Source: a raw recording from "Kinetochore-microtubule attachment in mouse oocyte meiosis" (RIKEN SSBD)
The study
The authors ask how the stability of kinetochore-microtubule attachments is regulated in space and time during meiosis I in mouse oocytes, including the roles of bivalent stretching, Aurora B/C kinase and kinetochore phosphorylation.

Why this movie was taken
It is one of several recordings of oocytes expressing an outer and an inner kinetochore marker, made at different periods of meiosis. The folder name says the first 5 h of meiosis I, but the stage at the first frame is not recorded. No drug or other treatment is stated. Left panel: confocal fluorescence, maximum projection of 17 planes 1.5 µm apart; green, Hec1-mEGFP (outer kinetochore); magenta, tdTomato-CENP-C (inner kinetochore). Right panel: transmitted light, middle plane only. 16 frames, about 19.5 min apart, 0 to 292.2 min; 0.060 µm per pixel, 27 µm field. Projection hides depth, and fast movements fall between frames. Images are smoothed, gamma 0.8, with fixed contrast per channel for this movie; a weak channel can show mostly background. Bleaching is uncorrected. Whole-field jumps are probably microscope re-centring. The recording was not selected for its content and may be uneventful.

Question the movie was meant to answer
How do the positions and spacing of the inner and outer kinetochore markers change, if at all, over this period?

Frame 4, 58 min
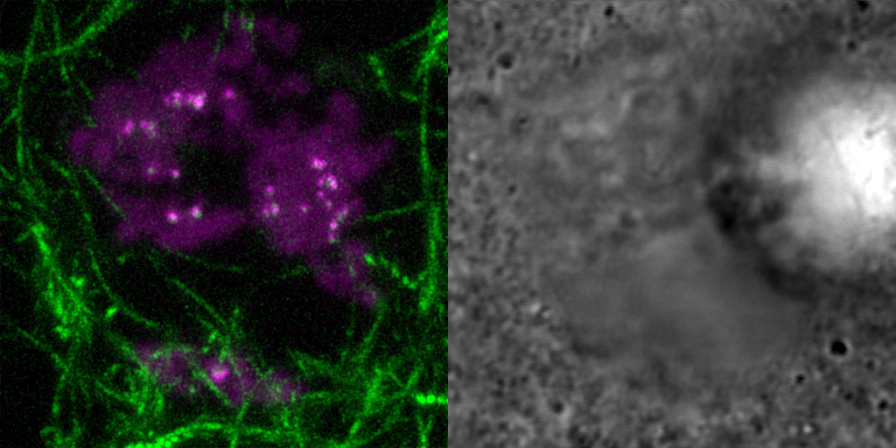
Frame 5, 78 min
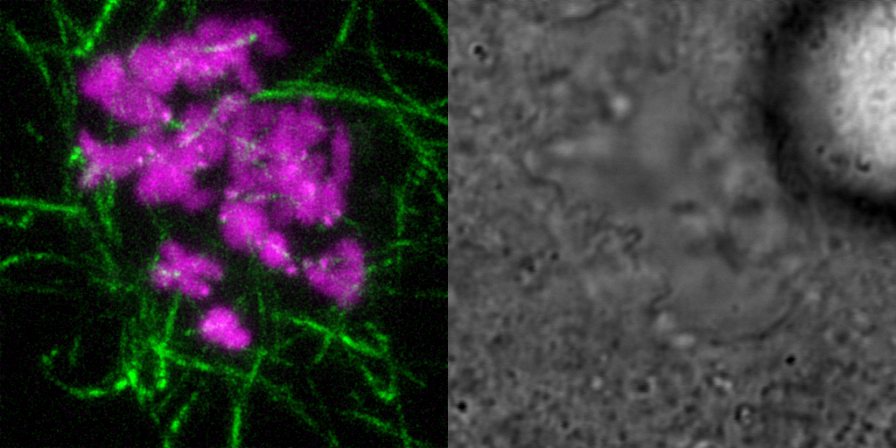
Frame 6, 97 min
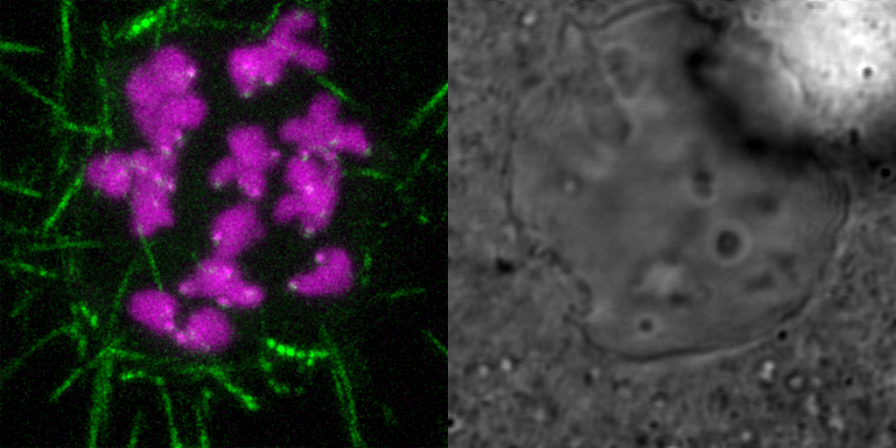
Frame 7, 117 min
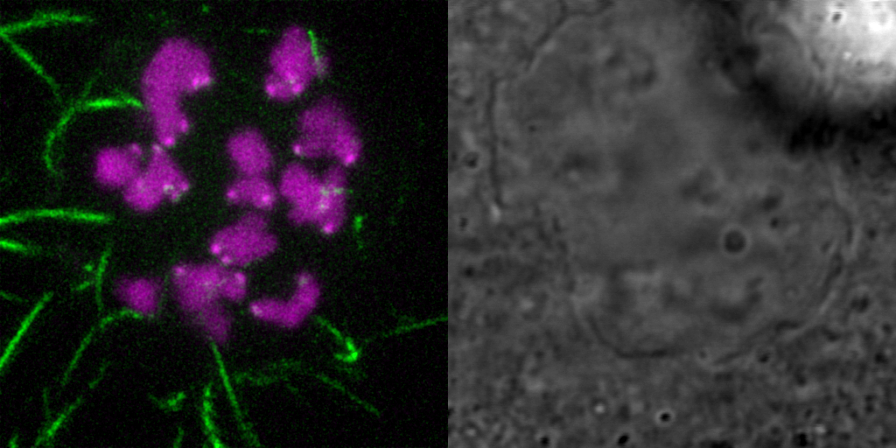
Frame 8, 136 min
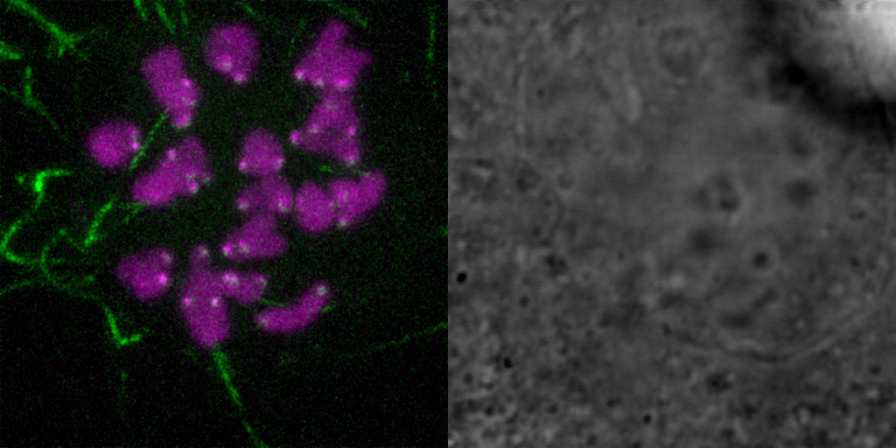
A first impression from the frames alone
CENP-C coats whole chromosomes after envelope breakdown, then fades from the arms while centromere foci persist. Seen: before breakdown, tdTomato-CENP-C is in foci and a dim nuclear pool. By 58 min it covers lumpy chromatin, the coat is brightest around 78 min, and it then dims to a faint veil by 292 min while foci stay distinct. Knowledge: CENP-C is a centromere protein, so an arm coat is unexpected. Inference: excess protein may bind condensing chromatin and then be released or outcompeted as meiosis proceeds. Bleaching would dim coat and foci alike, so it does not explain the rising contrast. Overexpression may cause the coat, but the timed loss would still need a mechanism.

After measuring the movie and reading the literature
Tagged centromere protein coats chromosomes, then fades
In four of four live mouse eggs, a fluorescent version of the centromere protein CENP-C that covered whole chromosomes early in the first division faded strongly from the arms over about four hours, while the centromere spots showed no net fall in three eggs and lost about a third in one; why it fades was not tested.

CENP-C belongs at centromeres. In this oocyte the tagged protein is in foci plus a diffuse nuclear pool before envelope breakdown, lightly covers chromatin at 58 min, coats every visible bivalent at 78 min, and then fades from the arms while centromere spots persist.

The fade is seen in four of four oocytes followed from early meiosis I. Field-wide arm signal ends at 0.18, 0.17, 0.17 and 0.11 of its first value. Focus signal shows no net fall in three (1.06, 1.36, 1.14) and falls to 0.68 in the fourth, L9. In the main movie, kinetochores chosen from the Hec1 channel confirm stable foci from 136 min on, under three assumed display exponents; before that the check fails, so the early focus values are weaker.

Projection matters. Crowding and stretching inflate the fall: isolated bivalents fade less in three of four movies, ending at 0.47, 0.35, 0.37 and 0.12. The one bivalent followed at constant projected area still loses almost two thirds of its arm signal in about 100 min. The direction is safe; the exact size is not.

Bleaching was the main technical worry. In densely imaged L13, arms and foci decline together (0.0217 and 0.0209 per min), so bleaching alone does not select arms there. This is one oocyte with unrecorded laser power. MII L6 disagrees (arms 0.0097, foci 0.0190), but its mask is unreliable and the bias would hide arm loss. Slow reloading of foci could still mask some bleaching.

The cause was not tested. The leading account is ordinary: surplus tagged CENP-C sticks to chromatin, helped by sequence-independent DNA binding (cited), then dissociates or is degraded, whereas binding at mitotic kinetochores is tighter. That the protein is in excess is inferred from its being an added construct; the same laboratory's later paper injects mRNA for a probe of this name. Kinase-timed release is compatible but unsupported. Transfer to centromeres may contribute little, as foci end higher in three of four. The first reader's observation holds; its "released or outcompeted" is plausible and undemonstrated, with degradation an equal alternative.

The nearest paper opened is PMC7253481, which uses this probe as a marker; the passages read do not discuss arms. What remains is the timed fade in these four oocytes. The source article's full text and Figure S2A,B could not be read, so it may already show or mention the coat. Users of this probe should subtract local arm signal when measuring early kinetochores.

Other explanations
1. Projection geometry (crowding at 78-97 min, later stretching): really contributes; isolated bivalents in main fall only about 2.1-fold where the field falls 3.9-fold. Not the whole effect: a single bivalent of constant projected area falls 2.8-fold (1 of 1 followed), but its thickness in z is unknown. As sole cause about 7%.
2. Photobleaching: selective arm loss not produced in L13 (1 of 1 usable control). Not fully excluded, since slow reloading of foci over hours could mask bleaching there and laser power is unknown. As main cause about 8%.
3. Scaling or clipping: trend holds under exponents 1.0-1.5 and clipping is negligible. Under 3%.
4. Bleed-through or a DNA label in red: green over arms is flat; no chromatin label before breakdown. Under 3%.
5. Kinase- or phosphatase-regulated change in chromatin affinity: compatible, untested; about 12%.
6. Degradation versus dissociation of surplus: not separable, cytoplasm is at the black level. Both lie inside the leading class.
7. Transfer from arms to centromeres: foci end higher in 3 of 4, lower in 1 of 4; a small contribution is possible, and amounts cannot be balanced in projections.

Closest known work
Nearest opened: PMC7253481 (passages read; same laboratory): tdTomato-CENP-C mRNA (0.7 pg) as kinetochore marker in mouse oocytes. Same probe name; passages read do not mention arms; figures not seen.
Others, passages only:
- PMC13679647: mNeonGreen-CENP-C from injected mRNA at kinetochores of mouse oocytes; overexpression alone gave no alignment or segregation defect. Arms not discussed for CENP-C in passages read.
- PMC8942963: CENP-C mobile in interphase, immobile at mitotic kinetochores through CENP-A binding, chicken cells; endogenous tag, no arms.
- PMC11879092: sequence-independent DNA binding of plant CENP-C/KNL2, citing the same for human CENP-C; no time course.
- PMC10721191: Drosophila oocytes; excess CID spreads on chromatin and recruits CENP-C; no timed loss.
Left as new: only the timed arm fade with foci largely maintained, in four mouse oocytes carrying a tagged CENP-C.

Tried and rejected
- Green-channel picks before frame 8: contaminated by Hec1 filaments and crowded arms; there excess is near the arm-texture null. So early focus values rest on the 15 brightest red foci, which could include arm texture.
- Median over all red foci: 95-234 detections at frames 5-9 count arm texture.
- Isolated-component averages: few and changing bivalents, yet kept and reported because they fade less than the field median in 3 of 4 movies.
- Mass balance of pool against coat: not claimed, projections are not sums.
- MII L6 rates: chromosomes leave the field and the mask catches haze; the numbers disagree with L13 and are reported above.
- Followed bivalent at frames 14-16: segmentation failed.

